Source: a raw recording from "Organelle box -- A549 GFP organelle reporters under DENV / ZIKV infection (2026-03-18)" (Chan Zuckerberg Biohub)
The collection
Live A549 human lung adenocarcinoma cells, each well carrying one GFP-tagged organelle marker, were imaged in 3D every 6 h on a spinning-disk confocal in dengue-infected, Zika-infected and two uninfected control wells, to record organelles and cell state together over time.

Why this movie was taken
It is one of nine fields from the Zika well (D2) with the TOMM70 marker; dengue and uninfected fields share its layout and fixed contrast. It was not chosen for what it shows and may be uneventful. Left: GFP-TOMM70, mitochondrial outer membrane, a maximum projection that may not span the full cell depth, reduced in size, gamma 0.7; the brightest parts can saturate. Right: label-free phase, one plane, reconstructed from brightfield. No channel reports which cells are infected. Four frames, at 0, 6, 12 and 18 h after the first; filming began a few hours after virus was added, dose not given. 0.353 µm per pixel. Cells can move, divide or detach unseen between frames. Bleaching, drift and focus are uncorrected. Fields of one well may overlap and are not independent replicates.

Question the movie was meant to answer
In a well given Zika virus, do the mitochondrial network and the cells' number, shape or appearance in phase change over 18 h, and if so, how?

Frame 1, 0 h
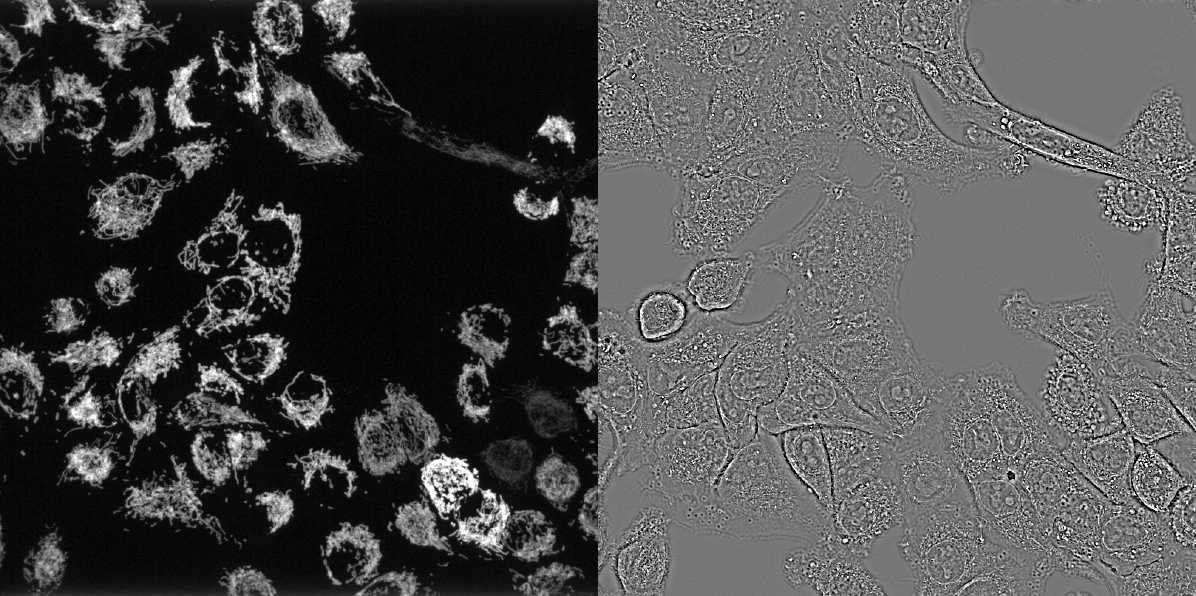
A549 cells are epithelial-like lung tumour cells that spread as a flat sheet. Their mitochondria form a network that is continually remodelled by fusion and fission and carried along microtubules. TOMM70 is an outer-membrane receptor that accepts chaperone-delivered precursor proteins for import, and it also links to MAVS antiviral signalling (PMC7583919). Here the GFP tag traces mitochondrial shape and position, but does not report membrane potential or respiration. Zika virus replicates on remodelled ER, which contacts mitochondria. In other work, flavivirus infection has been linked to mitochondrial elongation in some settings (dengue, PMC12469820) and fragmentation in others (Zika, PMC7785723), so this well asks which, if either, emerges.

At this first time point, already some hours after virus was added, the population looks largely healthy. Most cells are well spread and adherent around cell-free gaps, which take up about a fifth of the field, and one stretched cell spans a gap with its mitochondria aligned along its length. Networks are mostly filamentous and perinuclear, from long threads that curve around the nucleus to dense clusters with short pieces at the edges. Two cells beside a gap are rounded with compacted mitochondria; they could be near division, loosely attached or stressed. Two neighbouring cells carry much more TOMM70 signal, while two others and the stretched bridging cell carry very little, probably through uneven tag expression. Nothing here identifies infected cells.

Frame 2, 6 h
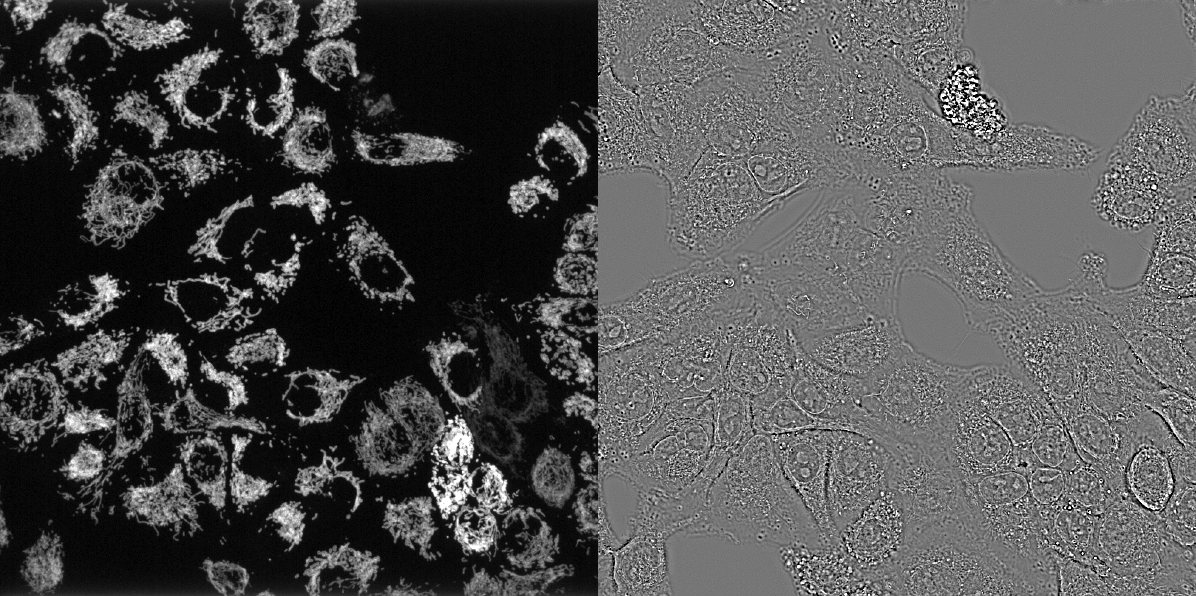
The sheet is still mobile and adhesive: cells have spread into the central cell-free space, leaving a much smaller gap. Two flat cells now occupy the place of the two rounded ones, so that pair probably re-spread, as daughters of a division finished shortly before 0 h would. The weakly tagged cell that bridged the upper gap is gone. Near where its body began lies a compact, blebbed, highly granular body with only faint, blurred TOMM70 signal, as low as that cell's, so the bridging cell probably lost its far attachment, retracted and died. The blunt tongue now reaching into the gap is a different cell: its TOMM70 signal is much stronger and its network intact. It probably came from the well-tagged spindle cell nearby, where there now seem to be two cells, by migration or division. The strongly tagged pair has become a group of about four, as if both had divided.

Mitochondria look shorter in some cells: one now at the gap edge and several neighbours carry rods and dots, while others beside them keep long threads. This may reflect fission outpacing fusion. The shift is still small, with about 10% more mitochondrial ends per unit length than at 0 h. Uninfected fields changed by 5% or less, but another Zika field hardly changed either, so ordinary variation could explain it at this stage.

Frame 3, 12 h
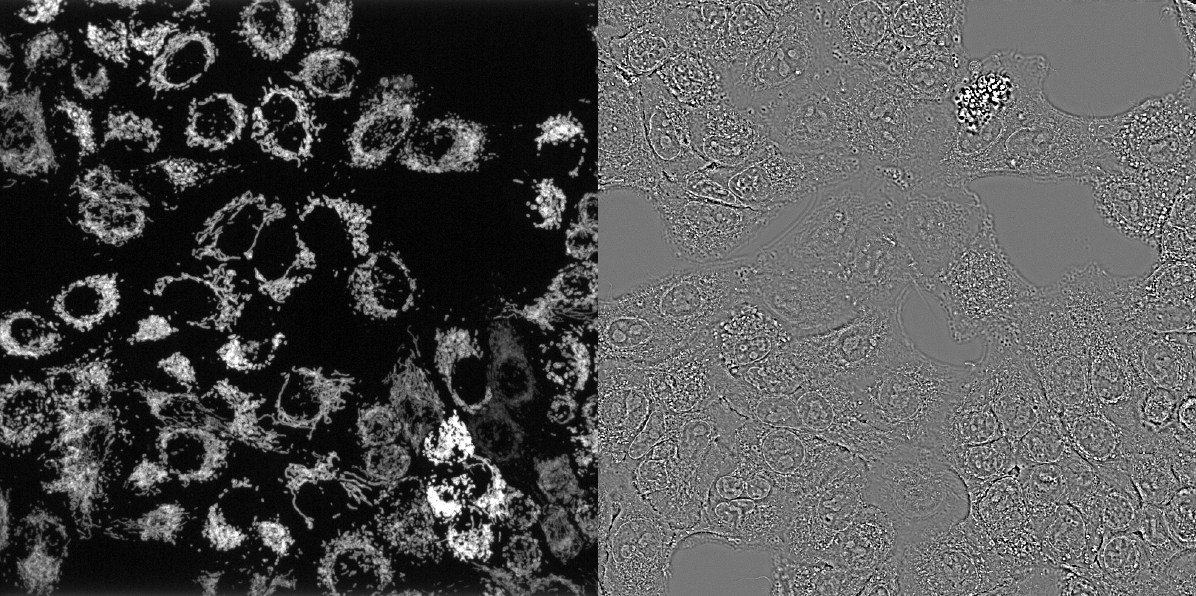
The sheet keeps spreading, without widespread rounding or loss, so any infection has not yet produced obvious cytopathic damage. The central gap has narrowed to a slit, and open space is about half of that at 0 h. Where the tongue was, two broad, well-tagged cells now lie side by side and their lamella rejoins the cells across the upper gap, as lamellipodial crawling and new adhesion would produce. The granular body remains, now over or inside one of these spread cells, with a few faint, blurred TOMM70 spheres at its outer edge. The strong network around the nucleus beside it belongs to the spread cell. The body is therefore probably a cell remnant that a neighbour has overgrown or is engulfing.

Short mitochondria are now more common: many cells have rods and beads, in several cases in near-complete rings around the nucleus where there had been crescents or longer threads. Mitochondrial ends per unit length are almost a fifth above 0 h, and about a tenth above in two other Zika fields, but within 5% of their start in three uninfected fields imaged the same way. Continued fission or reduced fusion is the likely process, while cell spreading may help open the rings. Long tubules persist in some cells, one ending in a bulb, so the response is uneven. Since uninfected cells met the same light, light stress alone is an unlikely cause; infection, crowding and differences between wells remain possible.

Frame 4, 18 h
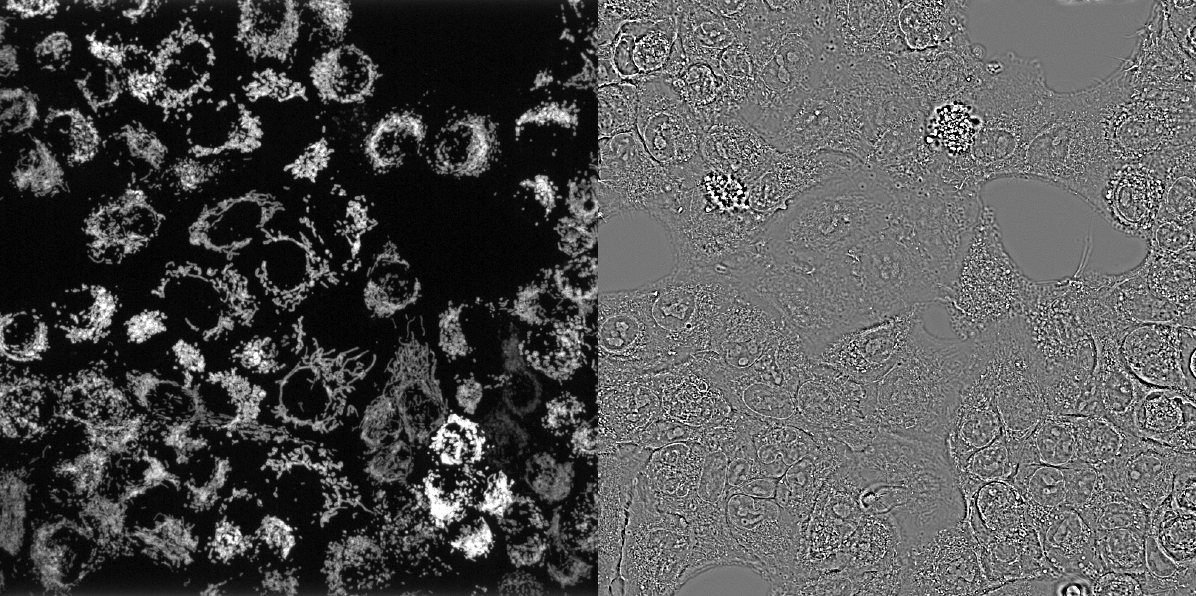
The sheet is still adherent and closing its gaps at 18 h, with open space down to about a third of its starting area, so these cells show no widespread cytopathic effect. The central slit has shrunk to a small notch and cells at the lower right are tightly packed. Damage stays local: the first granular body persists beside a nucleus but has lost almost all its TOMM70 signal, as expected of a remnant being broken down. A second, coarsely granular body has appeared at the upper left, about where a narrow, squeezed cell lay at 12 h. Most of it lacks TOMM70, but a bright, clumped knot of signal sits at one edge, which may be its own collapsed mitochondria or part of the neighbour's network. It is probably a dying or heavily vacuolated cell.

Short mitochondria remain common but across the field the shift has nearly levelled off: ends per unit length are about a fifth above 0 h, little more than at 12 h. Single cells still change, some from threads to beads and short rods, consistent with fission outpacing fusion, while others keep or extend long, branched tubules. One ring has become a one-sided crescent, so mitochondria are also being repositioned around nuclei. Two other Zika fields reach a similar rise by now, whereas three uninfected fields stay within a tenth of their start. Zika is therefore a reasonable candidate, but with one Zika well compared, a difference in crowding or between wells could still contribute.

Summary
A549 cells crawl, adhere and divide as a sheet, while fusion, fission and microtubule transport continually reshape their mitochondria. TOMM70 traces this shape but not mitochondrial function. At 0 h most cells were flat around large gaps, with largely filamentous perinuclear networks; two cells were rounded. By 6 h cells had spread into the central gap and the rounded pair had probably re-spread. The weakly tagged cell bridging the upper gap was gone, a granular body with equally faint TOMM70 had appeared near its place, probably its remains, and a different, well-tagged cell reached into the gap. Some cells carried rods and dots. By 12 h two broad cells had rejoined the sheet across the upper gap, and short mitochondria, often in rings around nuclei, were more common. By 18 h the central gap was a small notch, the lower right was crowded and a second granular body had appeared. Many cells held beads and short rods, consistent with fission outpacing fusion, though the shift had nearly levelled off and others kept long tubules. The sheet stayed adherent throughout.

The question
Yes, in part. Mitochondria shorten in many but not all cells: ends per unit length rise by about 10% at 6 h and 20% at 12 and 18 h. Two other fields of this well also reach about 20% by 18 h, whereas three fields from two uninfected wells change by -4 to +8%. Image sharpness did not fall, so defocus is an unlikely cause. Uninfected fields with similar open space also had fewer ends, so crowding alone may not explain it. Cells spread and fill gaps, with open space falling from 21% to 7%, and their number rises from roughly 60 to 85 by a rough eye count; gaps close in uninfected fields too. Phase shows no widespread rounding or detachment, only two granular bodies by 18 h. That fits other work, in which A549 cultures with intact RIG-I kept their confluency for days after low-dose Zika infection (PMC7349056). The shortening goes with the Zika well, but infected cells are unidentified, the fields may overlap and only one Zika well was compared, so a well effect cannot be excluded.

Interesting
1. Neighbouring cells diverge: at 18 h a central cell keeps long, branched tubules while others nearby hold fragments. Other work found fragmentation in Zika-infected neural cells at 24 h that scaled with viral protein (PMC7785723), so the mixture could reflect infection state, or cell-cycle stage or stress. The contrast is clear, its cause unknown. Staining for viral envelope protein or double-stranded RNA plus a cell-cycle marker, on the same cells after imaging, would test it.

2. Strongly tagged cells go from two at 0 h to about four by 6 h, as if both divided and passed on high expression. One already had thick, clumped mitochondria at 0 h, whereas weakly tagged cells keep fine threads, so excess TOMM70 may promote clustering. But a strongly tagged pair in an uninfected field keeps long threads for 18 h, so high expression alone may not be enough. I have low confidence, since saturation merges bright structures. Lower exposure, lineage tracking and an untagged mitochondrial dye would help.

3. The first granular body loses its faint TOMM70 signal between 6 and 18 h while lying against a spread neighbour, which suggests a dead cell being cleared. The second, at 18 h, could be another or a vacuolated cell; other work reports Zika-induced vacuoles in neural progenitors (PMC9555206). Coarse granules alone do not mark infection: an uninfected cell carried them for 18 h with an intact network. Membrane, lysosome and death dyes with frequent imaging, in infected and control wells, would distinguish these.

